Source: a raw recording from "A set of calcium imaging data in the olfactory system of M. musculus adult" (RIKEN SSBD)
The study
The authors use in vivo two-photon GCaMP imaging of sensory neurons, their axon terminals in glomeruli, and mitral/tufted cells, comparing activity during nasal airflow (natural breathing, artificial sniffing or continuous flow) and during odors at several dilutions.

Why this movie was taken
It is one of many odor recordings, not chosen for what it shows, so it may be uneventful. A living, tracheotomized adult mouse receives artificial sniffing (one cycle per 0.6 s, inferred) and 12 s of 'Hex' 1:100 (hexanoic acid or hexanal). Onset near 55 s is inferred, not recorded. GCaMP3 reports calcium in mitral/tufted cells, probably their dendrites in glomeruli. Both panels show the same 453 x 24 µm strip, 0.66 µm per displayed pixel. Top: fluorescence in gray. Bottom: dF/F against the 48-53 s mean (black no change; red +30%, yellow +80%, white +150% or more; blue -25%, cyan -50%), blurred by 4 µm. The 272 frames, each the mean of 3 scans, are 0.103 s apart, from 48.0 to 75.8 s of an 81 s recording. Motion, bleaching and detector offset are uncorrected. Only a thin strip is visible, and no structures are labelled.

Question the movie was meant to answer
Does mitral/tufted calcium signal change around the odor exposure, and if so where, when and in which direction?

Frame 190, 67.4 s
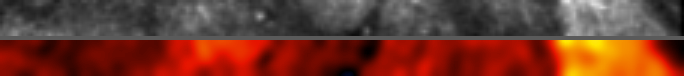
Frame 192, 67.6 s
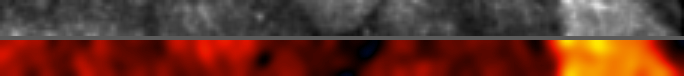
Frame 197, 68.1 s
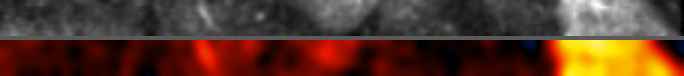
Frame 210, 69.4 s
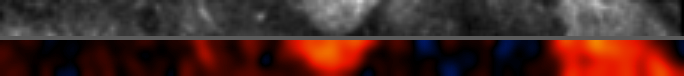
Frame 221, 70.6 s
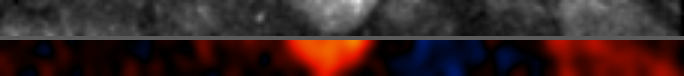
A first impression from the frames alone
Tufts already excited by the odor fire more strongly after its inferred offset. Frames: after 67.0 s most territories relax. The strip-end tufts do not fall between sniffs, and they climb to about +90% at 67.9-68.4 s, above any of their peaks in the last 4 s of odor. They relax by 71.3 s. The summary reports the same in the repeat trials. Knowledge: bulb offset responses are described mainly in glomeruli that the odor did not excite, so an offset rise on top of an adapted excitatory response is less expected. Inference: three sources are possible. Falling concentration could relieve receptor depolarisation block or desensitisation, so firing recovers as odor dilutes. Lateral or periglomerular inhibition driven by the neighbours could be lifted. Odor could also linger while flow changes. The first predicts that the rise grows with odor strength.

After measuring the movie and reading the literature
A responding glomerulus surges when the odor stops
In all four repeats in one field, one patch of mouse olfactory bulb that was already responding to an odor became more active for about two seconds just as its neighbours shut down, for a reason these movies cannot settle.

What cannot be tested comes first. No other dilution, blank valve trial, sensory-axon movie, drug or odor-detector trace was available, so the cause is open. The offset time is inferred from the collapse of neighbouring signals.

What is seen: the strip crosses several territories, probably glomeruli filled with mitral/tufted dendrites. All are excited from about 55 s and follow the 0.6 s sniff rhythm. At about 67 s this odor response collapses almost everywhere. The territory at the right end instead rises. Its calcium (dF/F, gamma-corrected) averages 1.21 over the last six odor sniffs, then 1.28, 1.84 and 1.62, and fades over about four seconds. Its peak, 2.06, exceeds the 1.77 maximum of the last four seconds of odor but not the 2.79 onset peak. The same happens in 4 of 4 trials, by 9 to 29% over the late-odor maximum. All share one field and odor, so this is reliability of one territory, not a general property.

Processing did not produce it. It appears with and without gamma correction and in both panels, across 95-98% of the territory's pixels with the same map as the odor response, while the gaps beside it fall. Averaging three scans cannot make a two-second rise.

Two explanations are nearly level. In the first (about 38%), sensitive sensory neurons are partly blocked by strong odor and recover as it thins. The nearest known paper, Conway and colleagues (PMC11633753), describes strong adaptation and a delayed rebound of this kind in the most odor-sensitive glomerulus. Several measurements count against it here. The territory adapts no more than its neighbours (0.51-0.56 against 0.43-0.56), never drops below baseline in odor, and has a full onset peak. Its bursts are not clearly shortened. They move earlier, during odor and again after offset, whereas thinning odor should usually delay them. I withdrew an earlier claim of truncated bursts.

In the second (about 35%), inhibition from neighbours is lifted when they stop. The failure to fall as they collapse, and the filling of troughs from 0.64 to 1.19, fit this. The peak comes 1.0-1.6 s after the neighbour's last sniff peak, which is late for simple release. Altered delivery (about 17%) lacks any control.

Post-odor rebound in a mouse glomerulus is known. What remains new is one territory whose rebound rides on a persisting, ordinarily adapted response, unlike the largely separate ON and OFF ensembles in PMC13066794. The record holds no paper text and I could not find the source paper, so whether it plots this is unknown. Comparing dilutions and imaging sensory terminals would decide.

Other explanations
1. Disinhibition (about 0.35): lateral, periglomerular or granule inhibition ends when neighbours stop, while END keeps some drive. For: END fails to fall as A, C and D collapse, its troughs fill, and it leads A within the sniff by about 0.12-0.14 s late in odor. Against: it peaks 1.0-1.6 s after the neighbour's last peak, when C and D are already low; needs residual drive. No GABA test.
2. Delivery (about 0.17): altered flow, a puff at valve closure, or lingering odor. No detector or blank. Against a plain puff: A, C, D and left, also odor-driven, fall at once. A puff seen only by one very sensitive receptor is not excluded. Lingering odor is compatible with either explanation above.
3. Two finely mixed cell sets, one ON and one OFF (about 0.07). Against: nearly identical maps; not resolvable in neuropil.
4. Motion, focus or display artefact (about 0.03). Against: 4 of 4 trials, sniff-locked, same map, flanking gaps fall, present without gamma correction and in the other panel.

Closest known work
Nearest: PMC11633753 (Conway et al. 2024; passages opened). Same: mouse mitral/tufted glomerular calcium, an odor-driven glomerulus, strong odor, delayed post-odor rebound. Differs: theirs adapts to below baseline with a reduced peak under strong odor; END stays excited, adapts like its neighbours and has a full onset peak; odor differs; artificial sniffing here resolves sniff phase. Left as new: a rebound on top of a persisting, ordinarily adapted response, with troughs filling and phase advancing, in one territory.
PMC13066794 (2026; passages opened): ON and OFF glomerular ensembles nearly mutually exclusive. END is both; one exception does not contradict a population trend.
PMC6397952 (passages opened): change-sensitive cells nearly all (46 of 49) fire more to increments and less to decrements. END rises at a presumed decrement.
PMC3578271 (passages opened): OFF responses in juxtaglomerular neurons; different cells.
PMC7198493 (passages opened): depolarization silences sensory neurons, mainly without OMP; plausibility only.
PMC8127944 (passages opened): its tracking analysis leaves out offset dynamics.

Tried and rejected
Withdrawn on re-check: my claim that END's bursts are cut short during odor. Widths show mainly a phase advance, which removes the main local support for depolarization block, so its probability fell from 0.5 to 0.38.
Rejected: saturation, duplicate frames, lateral drift, a pixel subset; a strip-wide rise; the gamma step as cause. A first phase analysis used wrong sniff periods (0.636 s for T1 and T2) and was redone at 0.5975-0.599 s, now with all four trials.
Processing: each frame averages 3 scans (0.103 s), which smooths peaks but cannot create a 2 s rise. Phase leads of 0.1 s are about one frame and depend on fits over many sniffs; the shifts of 0.01-0.05 s are sub-frame and less secure. The strip shows only part of the territory; the excerpt leaves out only times before 48 s and after 75.8 s. The 4 µm blur applies to the bottom panel only.
The middle territory (x 310-365) also rebounds, but only after dropping near baseline and below its odor level. Two searches failed at the limit, so the literature search is incomplete.

